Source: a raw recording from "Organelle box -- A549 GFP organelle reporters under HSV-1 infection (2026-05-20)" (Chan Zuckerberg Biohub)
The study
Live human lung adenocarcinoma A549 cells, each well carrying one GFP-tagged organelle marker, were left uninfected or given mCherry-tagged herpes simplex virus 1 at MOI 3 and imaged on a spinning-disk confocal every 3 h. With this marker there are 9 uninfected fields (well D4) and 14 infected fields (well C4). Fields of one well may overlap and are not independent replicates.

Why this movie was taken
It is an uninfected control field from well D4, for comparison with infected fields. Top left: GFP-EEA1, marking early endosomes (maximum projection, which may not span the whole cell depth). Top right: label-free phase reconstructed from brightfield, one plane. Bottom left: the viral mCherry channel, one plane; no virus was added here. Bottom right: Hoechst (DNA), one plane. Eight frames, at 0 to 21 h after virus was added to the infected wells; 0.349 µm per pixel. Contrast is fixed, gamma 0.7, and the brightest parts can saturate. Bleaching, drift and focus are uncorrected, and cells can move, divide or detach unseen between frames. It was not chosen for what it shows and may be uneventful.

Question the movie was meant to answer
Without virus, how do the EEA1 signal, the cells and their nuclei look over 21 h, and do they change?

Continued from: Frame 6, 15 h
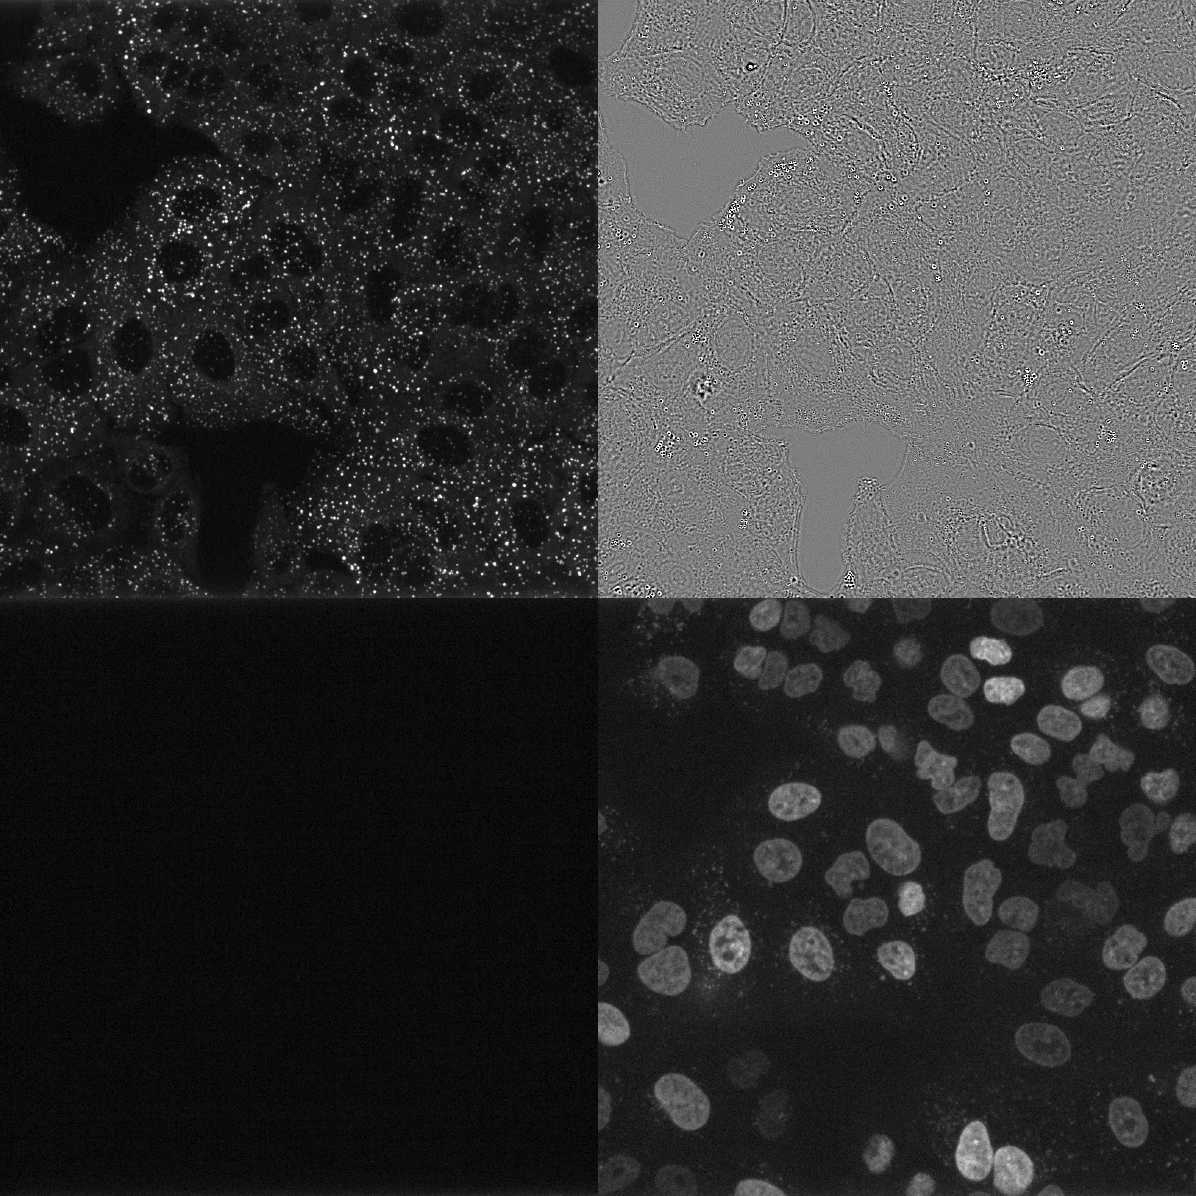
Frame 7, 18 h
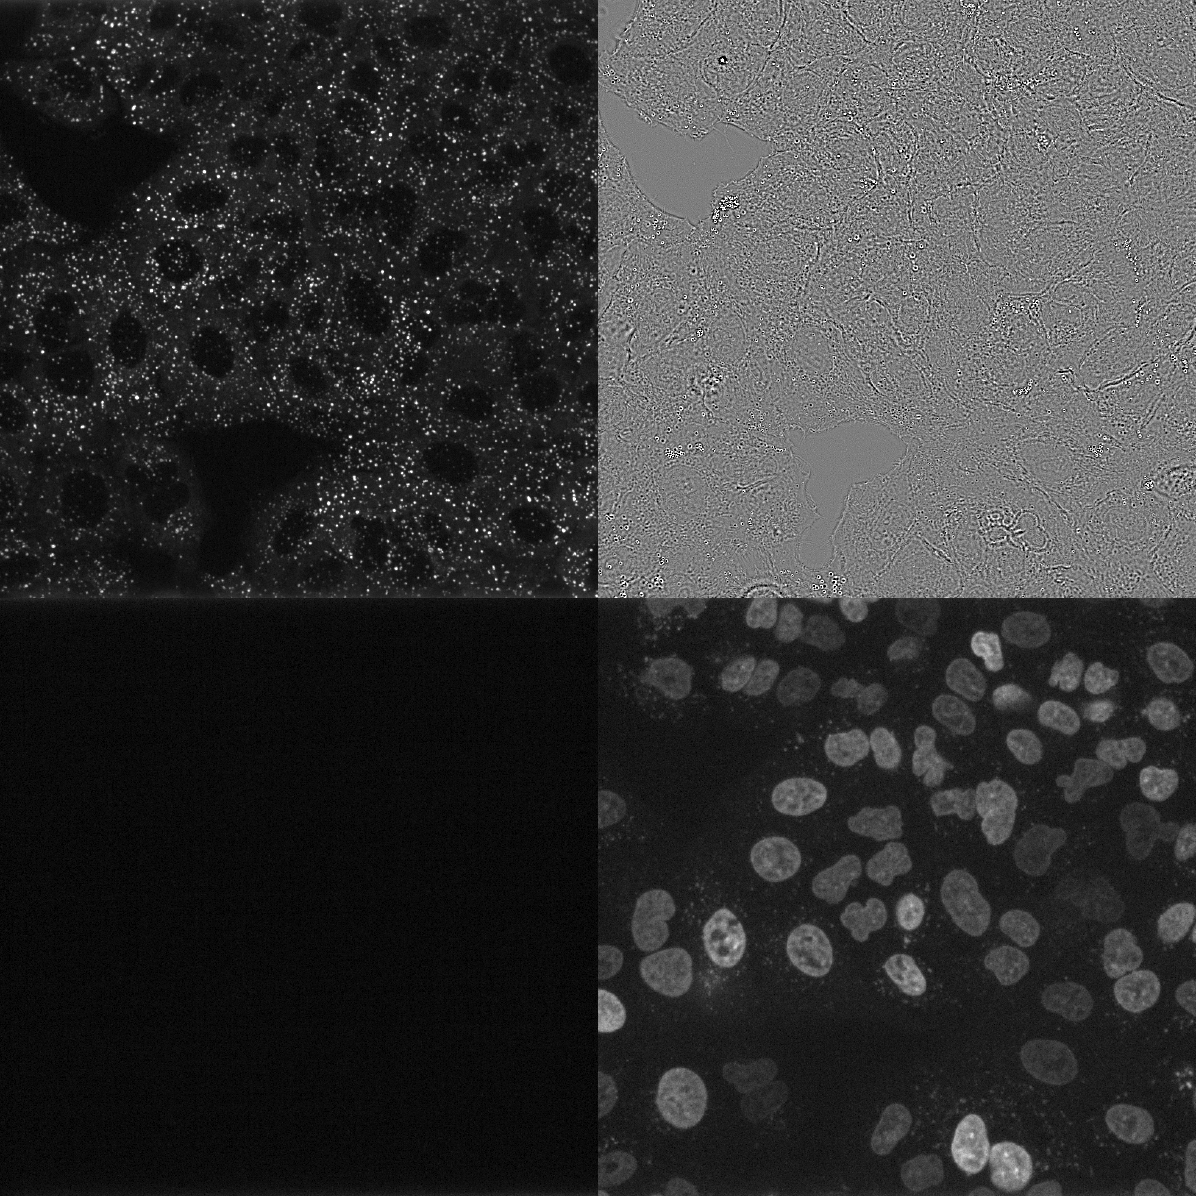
The cells are still proliferating and spreading, with no sign that 18 h of culture has disturbed their early endosomes. At least two divisions have probably been completed between frames: the large oval nucleus mid-sheet has given way to two smaller nuclei, and the bright oval at the upper right to an irregular pair. No clear metaphase plate is visible. A cell at the lower edge has rounded up and its bright nucleus has left the plane, so it may be entering mitosis.

The lower-left daughters have re-spread and show more EEA1 puncta around broader, closely paired nuclei, favouring cell height over lasting endosome loss. Neighbouring cells have advanced into both gaps.

Near the right edge, the rounded body still contains scattered Hoechst specks, consistent with the dead cell. Smooth rounded outlines beside the bright lower pair of nuclei may be vacuoles or blebs; no distinct EEA1 ring identifies them. The viral channel stays dark.

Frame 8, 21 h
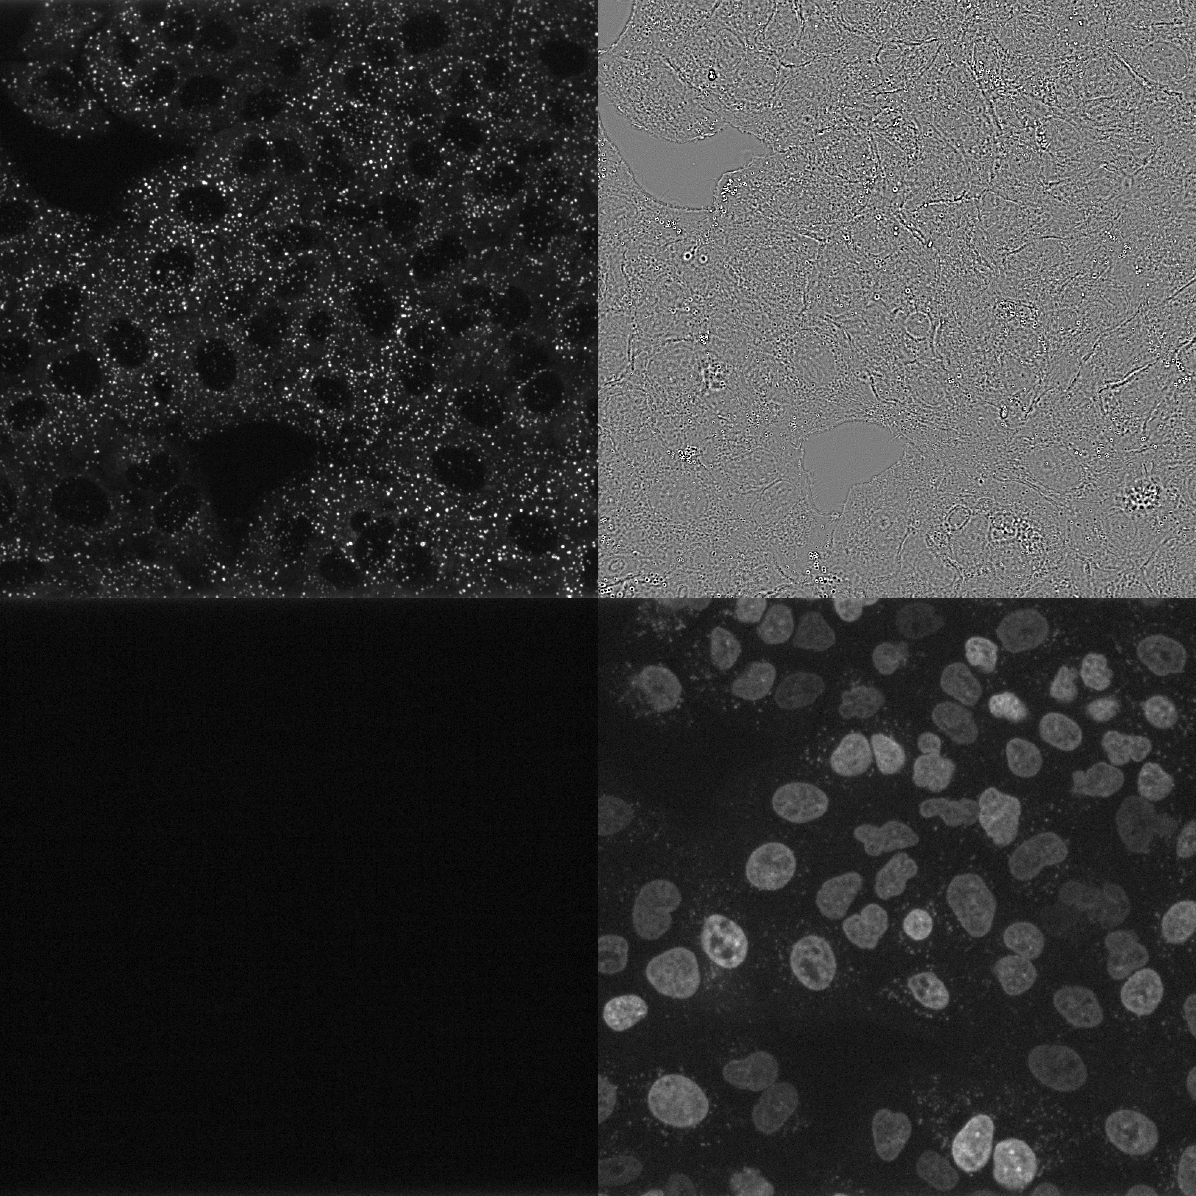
The cells are mostly spreading in this interval: nearly every nucleus from 18 h persists, with no clear mitotic figure, though the 3 h sampling cannot show that division has stopped. Cells have closed the narrow lower arm of the remaining gap, which shrank from about 1,250 to 920 µm², and advanced slightly into the upper-left one (about 1,500 to 1,260 µm²). The lower-left daughters' nuclei are clearer, probably because their cells have flattened into the plane. One upper-left pair has moved apart, as separating sister cells would.

The rounded cell at the lower edge has flattened, and a textured nucleus now lies nearby, but whether it divided is unclear. Mid-sheet, a lobed nucleus has a rounder neighbouring body, either a constricted lobe or a separate micronucleus. Beside the bright lower pair of nuclei, a smooth outline matches a round space lacking both GFP-EEA1 and Hoechst, so it is probably a vacuole; it has no EEA1 rim, unlike a young macropinosome. The granular body near the right edge has shifted without visible Hoechst specks, so the dead cell is probably degrading or out of plane.

EEA1 endosomes remain dispersed puncta excluded from nuclei, without obvious clustering or loss: about 90 detectable puncta per 1,000 µm² of cell area, as at 0 h, at similar brightness. In this uninfected field, 21 h therefore brought proliferation, crowding and sporadic death, but no evident collapse of the early endosomes. The viral channel stays dark.

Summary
These A549 cells sort internalised cargo through early endosomes, which EEA1 helps tether for fusion while the cells grow, divide and spread. At 0 h, cohesive islands bordered bare substrate, with dispersed EEA1 puncta in every cell. Cells then divided asynchronously. An anaphase-like cell and rounded cells appeared at 3 h, plate-like chromosomes at 6 h, and another group of mitoses at 12 h. At 9, 15 and 18 h no clear metaphase plate was visible, but new pairs of nuclei showed that divisions had finished between frames. By 21 h most cells were in interphase.

Visible nuclei rose from roughly 50 to between 75 and 80, including those cut by the frame edge; some may have moved in. Cell cover dipped from about 77 to 73% at 3 h as dividing cells rounded up, then rose to about 94% as daughters and neighbours spread, leaving two small gaps. One cell near the right edge was probably dying from the start. A second probable dead body lay on the left island at 0 h and changed position over the sheet. EEA1 endosomes remained dispersed throughout.

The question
Without virus, the EEA1 compartment stays punctate, dispersed and excluded from nuclei, with no obvious clustering, swelling or collapse from 0 to 21 h. Detectable puncta stayed at about 84 to 93 per 1,000 µm² of cell area, and their median brightness changed by less than 10%. Two other uninfected fields of the same well were similarly steady. In one infected field, puncta density fell from about 74 to 28 per 1,000 µm², so the same count can detect loss. The cells do change: they divide (3, 6 and 12 h), crowd together and fill gaps (15 to 21 h). Nuclei become more numerous, and some remain lobed. Hoechst dims even in nuclei that apparently never divided: the brightest pair fell by more than half in mean signal. Bleaching, dye loss or spreading of the dye in growing nuclei therefore probably contributes alongside dilution. The viral channel stays dark.

The movie answers clearly for overall appearance and puncta density, but only partly for subtle change: endosome traffic was not measured, 3 h gaps hide events, and crowding and cell height alter the projected signal. It is one field, and fields of one well are not independent.

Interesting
1. The brightest pair of nuclei, at the lower edge, persists from 0 to 21 h without visible division while neighbours divide. They may share one large cell, whose EEA1 puncta were brighter than average at 0 h (median about 1.4-fold). This could be a binucleate, cell-cycle-arrested cell with enlarged endosomes. Smooth outlines beside the nuclei from 15 h, one of them a space without GFP or Hoechst at 21 h, suggest vacuoles. Confidence is moderate for persistence, low for arrest. A membrane marker, FUCCI reporter and DNA quantification would test it.

2. The compact mid-sheet pair first seen at 9 h, probably sisters, differs in size at 21 h: one nucleus is still small and round (about 90 µm² against 130 µm²). Their total in-plane Hoechst is nearly equal at 21 h, which favours failed nuclear growth over unequal chromosome segregation. Confidence is low, because the division was not seen and each image is one plane. Histone imaging every few minutes in three dimensions would help.

3. Lobed nuclei and small adjacent DNA bodies recur, including where one interphase nucleus mid-sheet became two lobed nuclei after 6 h. They suggest mis-segregation or a weak nuclear envelope, although a joined lobe may leave the plane. Confidence is moderate for lobing, low for micronuclei. Lamin and centromere staining with z-stacks would distinguish them.

4. Two transient EEA1 rings, about 3 µm at 6 h and 5 µm at 12 h, appeared at the same upper-left free margin, the second in a ruffled protrusion. They are probably macropinosomes made by spreading cells. Confidence is moderate. Fluid-phase dextran imaged every minute would test it.

